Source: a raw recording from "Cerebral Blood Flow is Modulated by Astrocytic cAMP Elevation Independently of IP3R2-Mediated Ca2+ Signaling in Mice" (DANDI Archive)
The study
The authors ask whether a rise in astrocyte cAMP changes the diameter of brain blood vessels, and whether this needs calcium release through the IP3 receptor type 2 (IP3R2). bPAC, a bacterial enzyme that makes cAMP under blue light, was expressed in mouse cortical astrocytes by AAV. Control mice, IP3R2 knockouts, startle and whisker stimulation serve as comparisons.

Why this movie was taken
It is one of many recordings of vessels around a light pulse. A male bPAC mouse, 11 weeks, under ketamine-xylazine, is filmed over somatosensory cortex from above. The file lists the strain as B6.129S4-Itpr2(tm1Kmik), an IP3R2-knockout line; the caption does not confirm this animal's genotype. Albumin-mScarlet labels plasma; neither cAMP nor calcium is shown. Left: fluorescence. Right: smoothed change from the first 18 s (mid-grey none, white +5%, black -5%); two bright walls mean widening, two dark narrowing, one of each movement. Blue light: 18.9-19.9 s; its camera leak can dim all vessels. Four raw frames (5 Hz) are averaged per frame, 0.8 s apart, 0-119.2 s. Sideways shifts and broad brightness changes were corrected. Scale not recorded.

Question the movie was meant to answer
Does the diameter of surface vessels change after the blue-light pulse, and if so in which vessels, in which direction, when and for how long?

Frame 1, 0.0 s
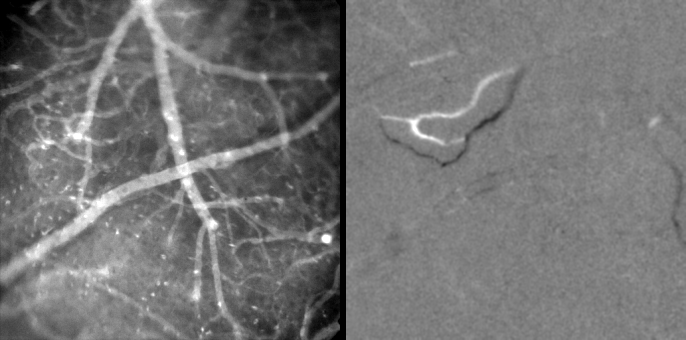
The cortical surface vessels are in their unstimulated baseline, with no clear change in diameter. Albumin-mScarlet fills the plasma, revealing a branching tree, a broad oblique vessel that seems to pass over the tree's main trunk, and finer tortuous vessels. The oblique vessel keeps an even calibre and gives off few branches, while the tree gathers many fine side vessels. In mouse cortex, arteries commonly cross over veins (PMC11291892), so the oblique vessel is probably an artery and the tree probably venous, but a plasma label cannot prove that.

In the brain generally, smooth muscle sets arterial tone, veins are more passive, and astrocyte endfeet contact vessels and can release vasoactive signals. Blue light should make bPAC raise cAMP inside astrocytes, testing whether this alters vessel diameter. If this mouse lacks IP3R2, a response would argue against a need for calcium release through that receptor, but its genotype is unconfirmed.

Light is still about 19 s away, and neither large vessel has paired walls along its length. The strongest signal lies between the tree's branches, where separate fine vessels meet: some are plasma-rich and bright, others dark, probably because unlabelled red cells exclude the albumin. These are neighbouring vessels with different contents, not the two walls of one vessel, and they cannot be a light response.

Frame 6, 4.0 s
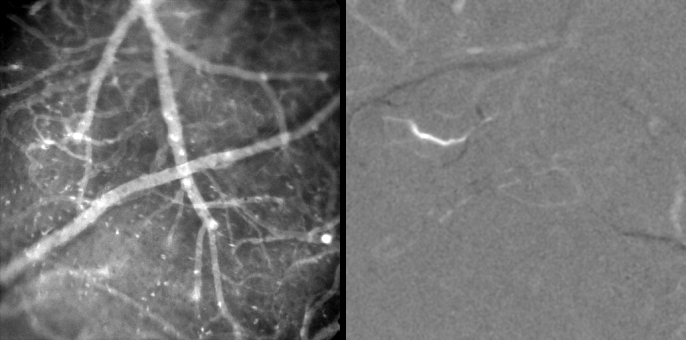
Plasma content shifts through finer vessels, still 15 s before the light, and the oblique, probably arterial vessel makes a small spontaneous swing. It carries faint bright lines along its margins between 1.6 and 3.2 s, equal to about 1% of its width, and these are nearly gone by 4.0 s. This is resting fluctuation in tone or pressure. The tree's trunk keeps its calibre.

The fine vessels between the tree's branches meet at junctions and change separately: the upper bright path fades, partly returns at 3.2 s and fades again, while a lower segment stays bright and the dark path weakens and recovers. This fits a fluctuating red-cell load, since unlabelled cells exclude albumin-mScarlet and plasma-rich stretches brighten. In capillaries generally, uneven partition of cells at branch points and brief stalls produce such swings.

A longer single dark line, crossing the upper tree, emerges by 1.6 s and strengthens. It may be a small vessel filling with red cells, but narrowing of an unresolved vessel or a focus shift could look the same. This spontaneous variability is the background for any light response.

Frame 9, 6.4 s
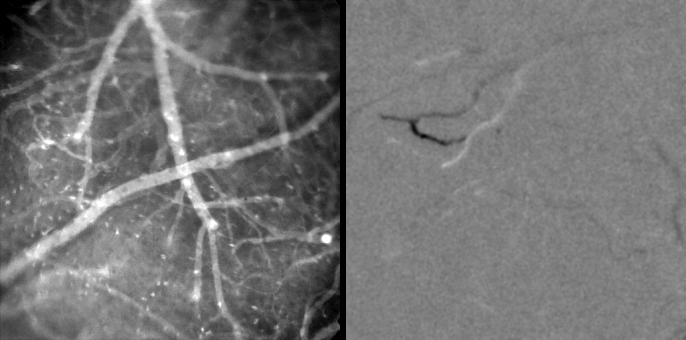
Plasma and red cells are swapping places in a small vascular network, while the large vessels keep their resting calibre more than 12 s before the light. In the loop between the tree's branches, the lower segment is plasma-rich at 4.0 s. By 4.8 s its signal weakens as the connecting vessel beyond it brightens, and a dark spot appears at the loop's far junction. The darkening then spreads along the segment, reaching the connecting vessel by 6.4 s, while the upper limb also darkens.

This ordered handover suggests flow toward the connecting vessel, with a red-cell-rich stretch probably replacing plasma. The connecting vessel stays bright because another small branch, bright from 5.6 s, now seems to supply plasma. Such convergence would suit a venule, though 0.8 s sampling leaves direction uncertain.

The long dark line across the upper tree has largely faded, favouring transient red-cell filling over sustained narrowing. Neither large vessel shows paired walls.

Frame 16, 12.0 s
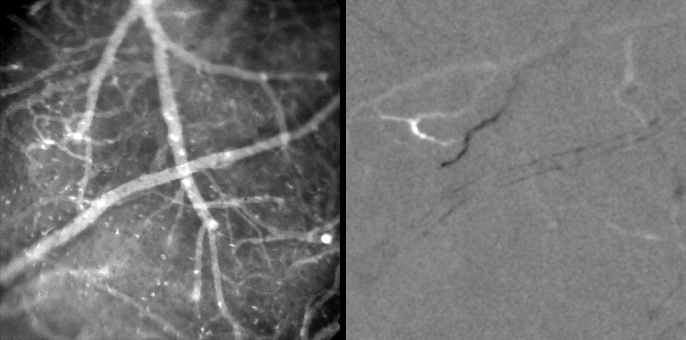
The small network swings from red-cell-rich back to plasma-rich, probably because a new plasma slug passes through, about 7 s before the light. The loop stays dark to 8.0 s and fades by 10.4 s. At 11.2 s its far end brightens first, and by 12.0 s the bright stretch has nearly reached the connecting vessel, which is now dark. This repeats the earlier order and strengthens the inferred flow direction.

The long vessel across the upper tree brightens at 11.2 s, just before the loop, and by 12.0 s a faint bright path links its outer part to the loop's inlet. The link shows that the two probably share a source, but not which way blood moves between them.

The oblique vessel narrows spontaneously: from about 9.6 s thin dark lines strengthen along both margins and its width falls about 1% by 12.0 s. The neighbouring trunk does not change, which makes a general focus drift less likely. In awake or anaesthetised mouse cortex, arterioles fluctuate in this way while venules hardly change (PMC12096159), so this favours an arterial vessel with slow vasomotion. Its later changes must be judged against this moving baseline.

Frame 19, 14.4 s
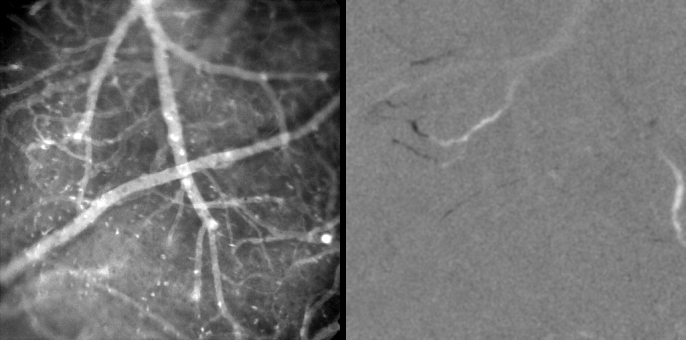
Plasma is washing out of the small network toward the upper tree, with red-cell-rich blood probably following, about 4.5 s before the light. From the loop's far junction, plasma brightens both limbs by 12.8 s. At 14.4 s that junction and the adjoining lower segment are dark, while the rest of the segment and the connecting vessel have turned bright. The upper end of the long vessel brightens after the upper limb and stays faintly bright as the limb clears, so its upper part is probably a draining venule, though overlap in depth could mislead.

A second plasma slug seems to pass through a fine vessel beside the tree's right branch, splitting between two daughters and brightening progressively farther along; these are separate branches, not paired walls.

The oblique vessel's dark margins largely fade by 14.4 s, leaving its width about half a percent below rest, so its spontaneous narrowing was brief. The trunk still shows no diameter change.

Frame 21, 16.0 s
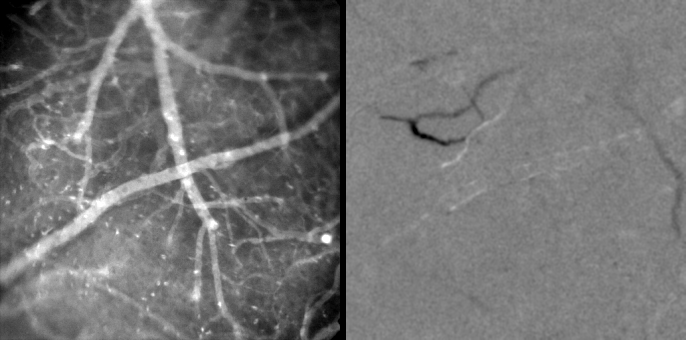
Red-cell-rich blood has probably replaced the plasma slug through most of the small network, still about 3 s before the light. The loop's lower segment is dark as far as the connecting vessel by 15.2 s, and the upper limb darkens toward the long vessel, reaching farther by 16.0 s. The connecting vessel stays bright because the second branch again brings plasma to the junction, as at 6.4 s; this repeat strengthens the case for converging, venule-like flow. Beside the tree's right branch, darkening follows the earlier plasma slug into a daughter vessel, supporting the inferred flow direction.

The oblique, probably arterial vessel now shows faint, broken bright lines along both margins, starting at 15.2 s and clearer at 16.0 s. Its width is about 1% above rest, the reverse of the dip at 12.0 s, which fits slow spontaneous vasomotion; marginal plasma could add to it. The trunk shows no paired walls. Swings of about 1% in the oblique vessel after the light would therefore not demonstrate a cAMP effect.

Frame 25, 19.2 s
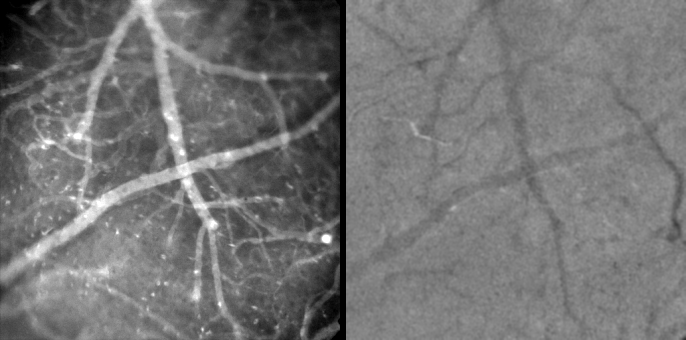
The light pulse has begun, but no vessel yet shows a diameter change. By 19.2 s the trunk, its branches and the oblique vessel all darken across their full width, without paired dark walls. Narrowing would darken mainly the margins, so this is best read as the blue-light camera leak. bPAC is probably starting to make cAMP now, but nothing here reports it, and a smooth-muscle response would generally need longer.

Small-vessel flow continues its own cycle. Red-cell-rich blood holds in the loop's lower segment through 17.6 s and thins by 18.4 s, as the connecting vessel also loses its plasma signal. By 19.2 s plasma brightens the segment from the far junction, again matching the inferred direction. Beside the tree's right branch, darkening advances along the fine vessel from 17.6 s to its lower end, probably a red-cell-rich stretch. Both changes began before the light. The oblique vessel's bright margins weaken by 18.4 s, leaving a trace along one side, so sustained widening is unlikely.

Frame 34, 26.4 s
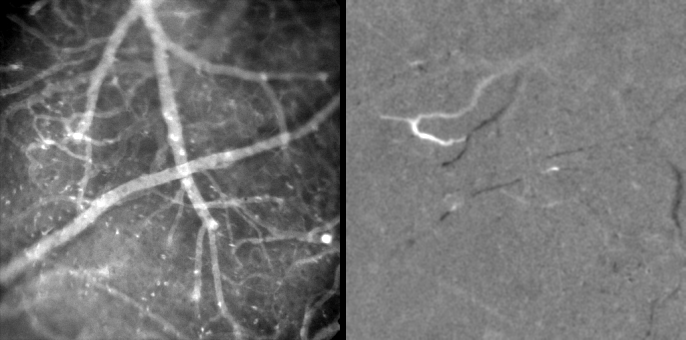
The tree's trunk and main branches keep their calibre for the first 6.5 s after the pulse, with no paired walls. Their full-width darkening is already gone at 20.0 s, supporting the light-leak reading. The oblique, probably arterial vessel does not change as a whole beyond its resting swings: its width is at most about 1% below rest by 26.4 s, with thin dark lines that are mostly one-sided.

Short stretches of that vessel behave differently. Beyond the trunk crossing, at a side branch, one margin brightens from about 21 s and the vessel there is 5-8% wider at 22-26 s. This could be a local relaxation of its wall or plasma filling the branch mouth; it follows the light by 1-2 s, but another bright patch farther along the vessel was already present at 16.0 s. Small bright points scattered through the tissue at 20.0-21.6 s mostly fade within seconds and are not vessel changes.

Small-vessel flow keeps alternating. Plasma leaves the loop through the connecting vessel, red-cell-rich blood enters from the far junction by 22.4 s, and a stronger plasma slug follows by 25.6 s, reaching the upper tree via the upper limb at 26.4 s. The connecting vessel and second branch are both dark then, the reverse of earlier, further supporting convergence.

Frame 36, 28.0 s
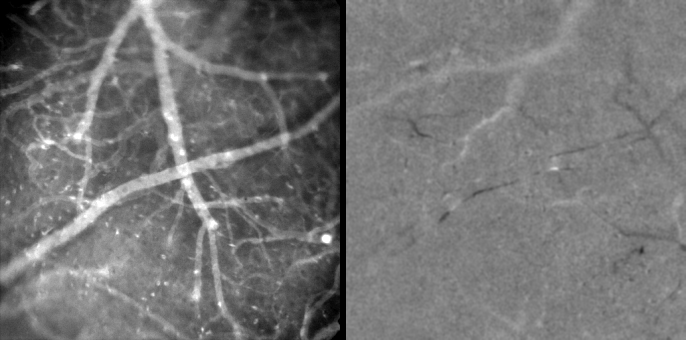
The small network is draining its plasma slug into a larger collecting vessel. As the upper limb fades by 27.2 s, plasma in the lower segment advances into the connecting vessel, and red-cell-rich blood probably follows, darkening the far junction at 28.0 s. The connecting vessel then stays bright from its second branch into a widening stretch that meets the long vessel.

That long vessel brightens from 27.2 s along both its arms and strengthens toward the top of the tree by 28.0 s. Fine branches merging into a broader trunk identify it as a probable venule or vein, strengthening its draining role. It brightens across its full width, without paired walls, after plasma arrives, so diluted red cells explain this better than dilation, although blur could hide slight widening.

The oblique, probably arterial vessel is starting to narrow: its dark lines lengthen and its average width is 1-2% below rest, just past its resting swings. The bright patch at its side branch persists, so the change is uneven along the vessel. The tree's trunk still shows no calibre change 8 s after the pulse.

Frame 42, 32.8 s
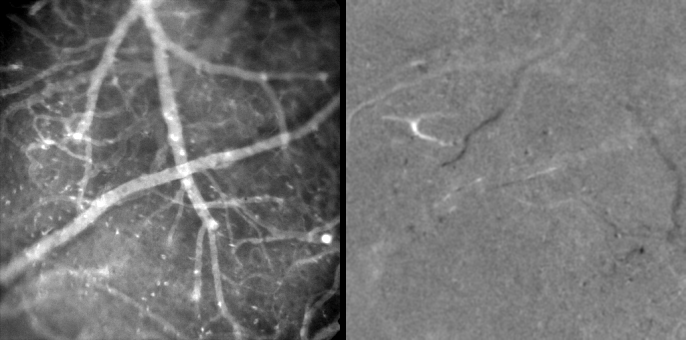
The oblique, probably arterial vessel narrows briefly, while the tree's trunk still holds its calibre 13 s after the pulse. At 28.8 s thin dark lines run along both margins over much of its length, and at 28.8-30.4 s it is about 2.5% narrower than at rest, twice its deepest dip before the light. The pairing weakens by 31.2 s, and by 32.8 s the vessel is back near rest as faint bright margins replace parts of the dark ones. This could be a larger turn of its spontaneous vasomotion or the first phase of a light response; with cAMP unseen, the two cannot be separated. The steady trunk makes a general focus drift less likely.

In the small network, red-cell-rich blood reaches the connecting vessel at 28.8 s, a weak plasma stretch follows at 30.4 s, and a strong plasma slug fills the far junction and both limbs at 32.8 s. The connecting vessel is dark then, continuous with the second branch, which probably now supplies red-cell-rich blood. A vessel crossing the oblique vessel's far end darkens across its full width at 28.8 s and partly clears, suggesting passing red cells.

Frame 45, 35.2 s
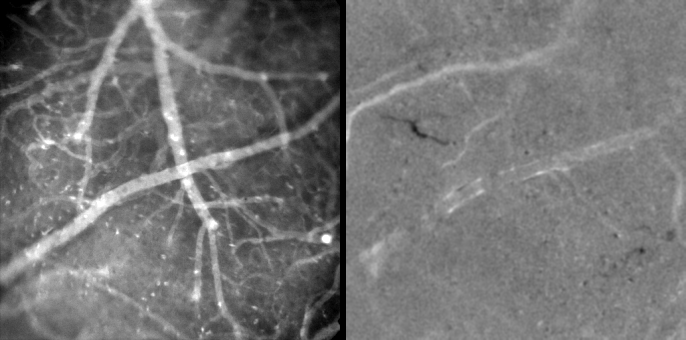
The oblique, probably arterial vessel is widening about 15 s after the pulse, while the tree's trunk still shows no calibre change. Bright lines flank it on both sides by 34.4 s, when its width first exceeds its resting swings. By 35.2 s they are stronger and run along two stretches, either side of where it crosses the trunk, and the vessel is about 2% wider than at rest. Both margins move outward together while the vessel's centre stays put, so this is widening rather than a side shift, and smooth-muscle relaxation is the likeliest cause in an artery. A delayed effect of astrocyte cAMP would fit, but so would a large vasomotor swing.

In the small network, the plasma slug moves through the lower segment at 33.6 s and into the connecting vessel at 34.4 s; red-cell-rich blood darkens the loop by 35.2 s. The long vessel's outer arm brightens across its full width, probably with plasma. At the oblique vessel's far end, plasma similarly follows a red-cell-rich stretch down the crossing vessel.

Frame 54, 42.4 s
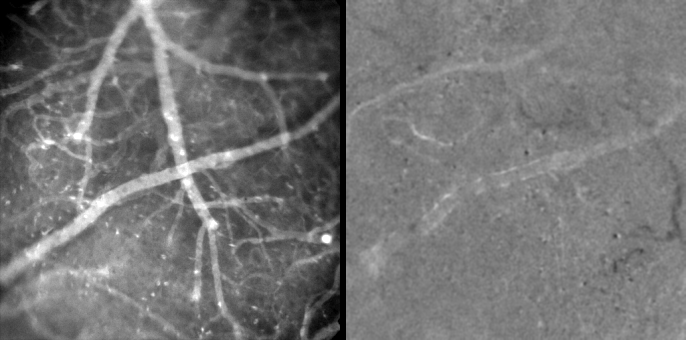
The oblique, probably arterial vessel reaches its greatest widening, about 3% above rest near 38 s, while the tree's trunk still shows no calibre change 22.5 s after the pulse ended. Its paired bright margins extend farther along it by 37.6 s, hold through 40.0 s and are weaker but present at 42.4 s, when less than 2% of the widening remains. It has lasted about 8 s, longer than the faint pre-light swings and two to three times their size, and most of the vessel's length takes part. The trunk it crosses stays within half a percent, so a general focus drift would not explain it. Relaxation of arterial smooth muscle is plausible, but whether astrocyte cAMP caused it is not shown.

Red-cell-rich blood fills the loop's lower segment to the connecting vessel by 36.8 s and the upper limb toward the long vessel by 40.0 s. The second branch meanwhile delivers plasma, again fitting convergence. The loop clears by 41.6 s, and plasma re-enters at 42.4 s. At the oblique vessel's far end, the crossing vessel turns dark across its full width by 36.8 s, probably with red cells.

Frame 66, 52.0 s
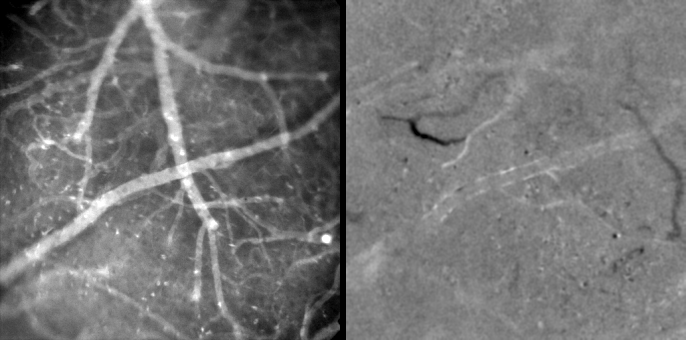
The oblique, probably arterial vessel remains widened, while the tree's trunk still shows no calibre change 32 s after the pulse ended. The widening sags to about 1% near 43 s and then recovers to 2-2.5%, its paired bright margins sharper and more continuous by 47.2-48.8 s and persisting to 52.0 s. It has lasted about 18 s, well beyond the brief pre-light swings, so a sustained fall in tone is now more likely than another such swing. A focus shift should also affect the trunk, unless the vessels differ in depth. One recording cannot link the change to cAMP.

Small-vessel flow still alternates. The long vessel carries a strong plasma slug across its full width at 44.0 s, gone by 47.2 s. Red-cell-rich blood probably fills the loop's lower segment at 48.8 s, thins by 50.4 s, then returns more strongly, also darkening the upper limb at 52.0 s. The second branch supplies plasma to the connecting vessel then, again fitting convergence. The vessel crossing the oblique vessel's far end clears at 48.8 s and darkens again, suggesting changing red-cell load rather than lasting narrowing.

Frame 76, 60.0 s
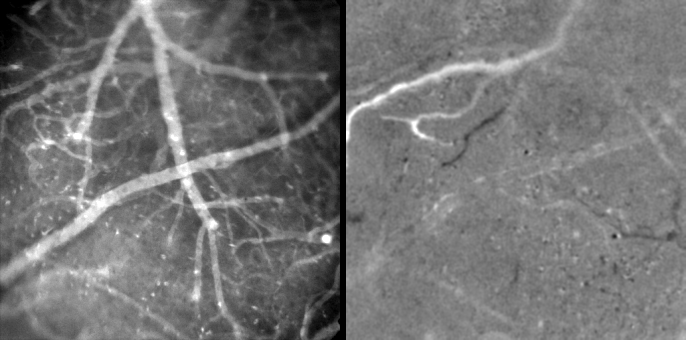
The oblique, probably arterial vessel starts to lose its widening about 40 s after the pulse ended, while the tree's trunk still shows no calibre change. Paired bright margins persist through 58.4 s, with the vessel still 2-3% wider than at rest to 57.6 s, about 24 s after they became clear; they weaken and break up by 60.0 s as the width falls close to its resting range. Returning smooth-muscle tone would fit. A transient delayed light effect and a slow vasomotor swing both remain possible.

The small network switches sharply from red cells to plasma. Red-cell-rich blood fills the loop to 54.4 s, weak plasma interrupts it at 56.0 s, and red cells return by 57.6 s. At 60.0 s plasma fills both limbs, while the second branch and connecting vessel turn dark. This repeated opposition suggests that the two feeders receive complementary shares of plasma and red cells upstream, probably at a capillary branch point.

The long collecting vessel brightens faintly at 58.4 s and strongly across its full width at 60.0 s, as at 44.0 s, favouring a plasma slug over dilation.

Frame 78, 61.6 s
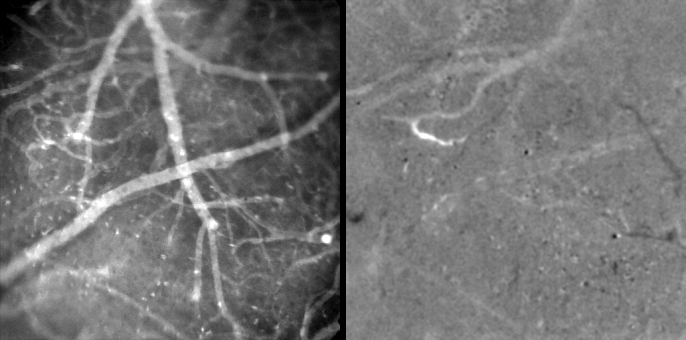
A plasma slug clears quickly through the long collecting vessel, while another moves more slowly through the small loop. By 60.8 s the collecting vessel's outer arm has dimmed as the stretch toward the top of the tree brightens; by 61.6 s both have nearly faded. This orderly passage across the full width strengthens the draining role and argues against dilation. The other arm then brightens faintly, probably with its own plasma.

In the loop, plasma strengthens along the lower segment and enters the connecting vessel at 61.6 s, just as red-cell-rich blood clears from there and the second branch. At the oblique vessel's far end, plasma runs down the crossing vessel at 60.8 s and a dark, probably red-cell-rich stretch follows.

The oblique, probably arterial vessel is nearly back to its resting calibre: its average width is under 1% above rest at 60.8 s and close to rest by 61.6 s, with weak paired bright margins left over only part of its length. The tree's trunk still shows no calibre change about 42 s after the pulse ended.

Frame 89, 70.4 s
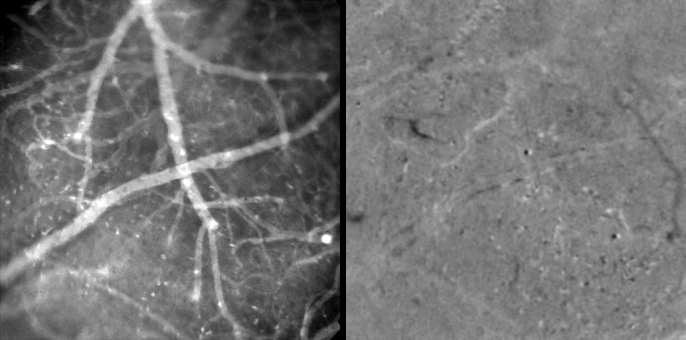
The oblique, probably arterial vessel has lost its widening, while the tree's trunk still shows no calibre change about 50 s after the pulse ended. Its width is at rest from about 62 s and the last paired bright margins break up between 63.2 and 65.6 s, so the widening lasted about 26 s, from 34 to 60 s. The vessel then drifts slightly below rest, by just under 1% at 68.8-70.4 s, with a broken dark line along part of it. That is still within the size of its pre-light swings and could be returning tone, a red-cell stream or a small shift. A transient, delayed light effect cannot be excluded as the cause of the widening.

The small network continues its alternation. Red-cell-rich blood fills the loop's lower segment by 63.2 s and thins by 67.2 s; a brief plasma slug fills it at 68.8 s before red cells return at 70.4 s. The second branch carries plasma in both red-cell phases and little at 68.8 s, again supporting complementary feeders. A fine vessel below the oblique vessel also brightens only briefly, at 68.0-69.6 s, probably with passing plasma.

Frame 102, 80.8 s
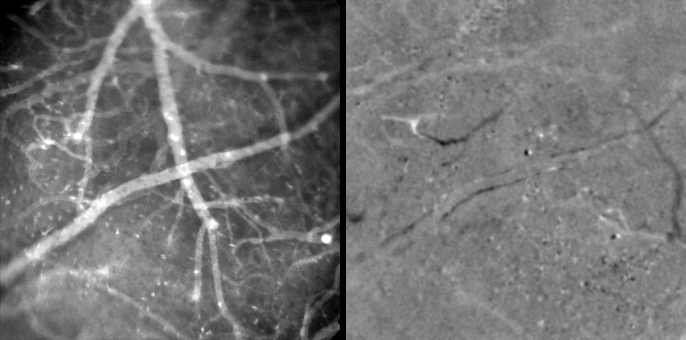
The oblique, probably arterial vessel is now narrowing, while the tree's trunk still shows no calibre change about 61 s after the pulse ended. Its width passes below its pre-light range after about 72 s and is 2.6% below rest by 80.0 s, as dark lines along it lengthen and sharpen from 73.6 s. They favour one margin before the trunk crossing and the other beyond it, with a fainter partner in places, so unequal movement of the two walls or a slight tissue rotation may contribute. A slow rise in smooth-muscle tone is the likeliest cause.

The long collecting vessel fills with plasma progressively from 73.6 s, brightens strongly across its full width to the top of the tree at 77.6 s, and largely clears by 79.2 s, again a passing slug rather than dilation. In the loop, red-cell-rich blood fills the lower segment through 75.2 s, thins at 77.6 s and returns at 79.2 s, also darkening the upper limb. By 80.8 s plasma enters at the far junction and pushes into both limbs behind it, as the second branch loses its plasma and darkens, repeating the feeders' opposition.

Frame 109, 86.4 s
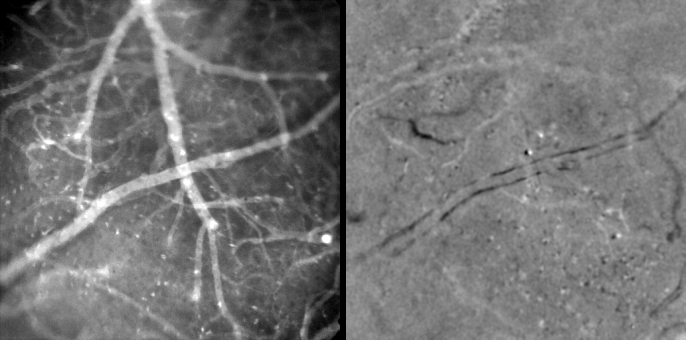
The oblique, probably arterial vessel narrows clearly, about 66 s after the pulse ended, while the tree's trunk still shows almost no calibre change. Its dark margins are uneven until 83.2 s, then pair along much of its length by 84.8 s and strengthen at 86.4 s, when it is about 5% narrower than at rest, four times its deepest pre-light dip. This pairing rules out tissue rotation or a one-sided red-cell stream as the whole explanation. Having widened and now narrowed, it behaves like an artery with slowly changing smooth-muscle tone; a rebound after a delayed light effect or spontaneous drift in tone could both produce this.

In the loop, a red-cell-rich stretch seems to stall briefly in the lower segment. It barely moves from 81.6 to 83.2 s while plasma backs up at the far junction and fills the whole upper limb, probably diverted there by higher resistance. By 84.8 s plasma occupies the lower segment, so the blockage has probably cleared. Red cells then enter from the far junction, and the connecting vessel and second branch turn plasma-rich by 86.4 s.

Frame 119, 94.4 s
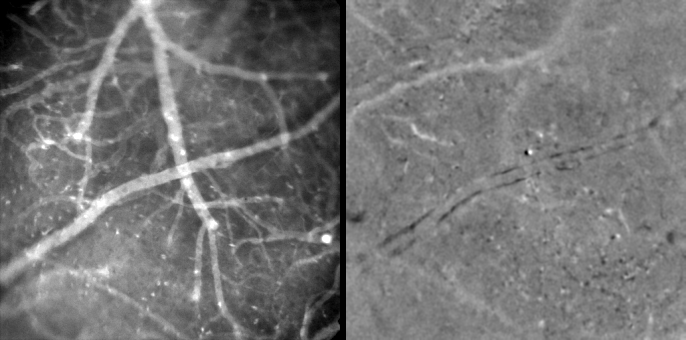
The oblique, probably arterial vessel stays narrowed to about 74 s after the pulse ended, while the tree's trunk shows almost no calibre change. It is narrowest at about 88 s, 5% below rest; its paired dark margins persist through 92.8 s and are thinner and more broken at 94.4 s, when it is 3.6% below rest, so the narrowing is starting to ease. Raised smooth-muscle tone, waxing and waning slowly, fits best, though a late light-linked effect cannot be excluded and slow focus drift may add to it.

In the loop, the red-cell-rich stretch moves into the connecting vessel at 88.8 s as plasma enters behind it; that plasma reaches the connecting vessel by 90.4 s. Red cells refill the lower segment at 92.0-92.8 s, with the second branch plasma-rich, and both reverse by 94.4 s, again fitting complementary feeders.

The collecting vessel carries a strong plasma slug at 88.0 s, nearly gone 0.8 s later, and a weaker one at 94.4 s. The vessel crossing the oblique vessel's far end clears by 92.0 s, suggesting departing red cells.

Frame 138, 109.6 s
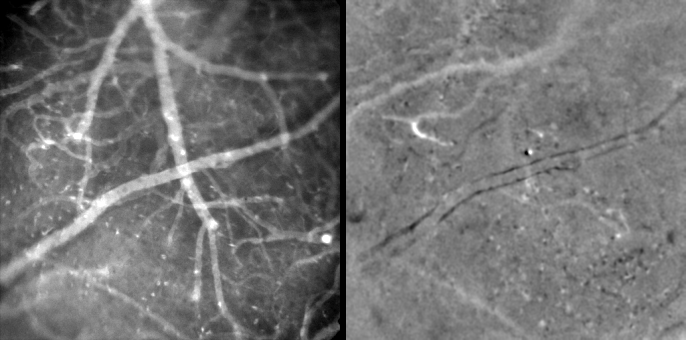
The oblique, probably arterial vessel eases and then narrows again, as strongly as before, about 82-90 s after the pulse ended. Its dark margins thin and break at 96.8-99.2 s, when it is only about 2% below rest, pair again by 102.4 s, are strongest near 107.2 s at 5% below rest, and remain at 109.6 s. Partial relaxation followed by renewed narrowing fits slow vasomotion on top of raised tone. The tree's upper trunk is unchanged; its lower part loses about 1% with no paired walls, which a slow change of focus could produce, so a little drift may also add to the oblique vessel's change.

The small network now looks plasma-rich more often. Plasma fills the loop's far junction and both limbs at 99.2 s, reaches the connecting vessel by 102.4 s, and a similar sequence follows from 104.8 to 107.2 s before the far junction refills at 109.6 s. The connecting vessel and second branch are dark at 99.2 and 109.6 s, again fitting complementary feeders. The vessel crossing the oblique vessel's far end repeatedly darkens and clears, probably with passing red cells.

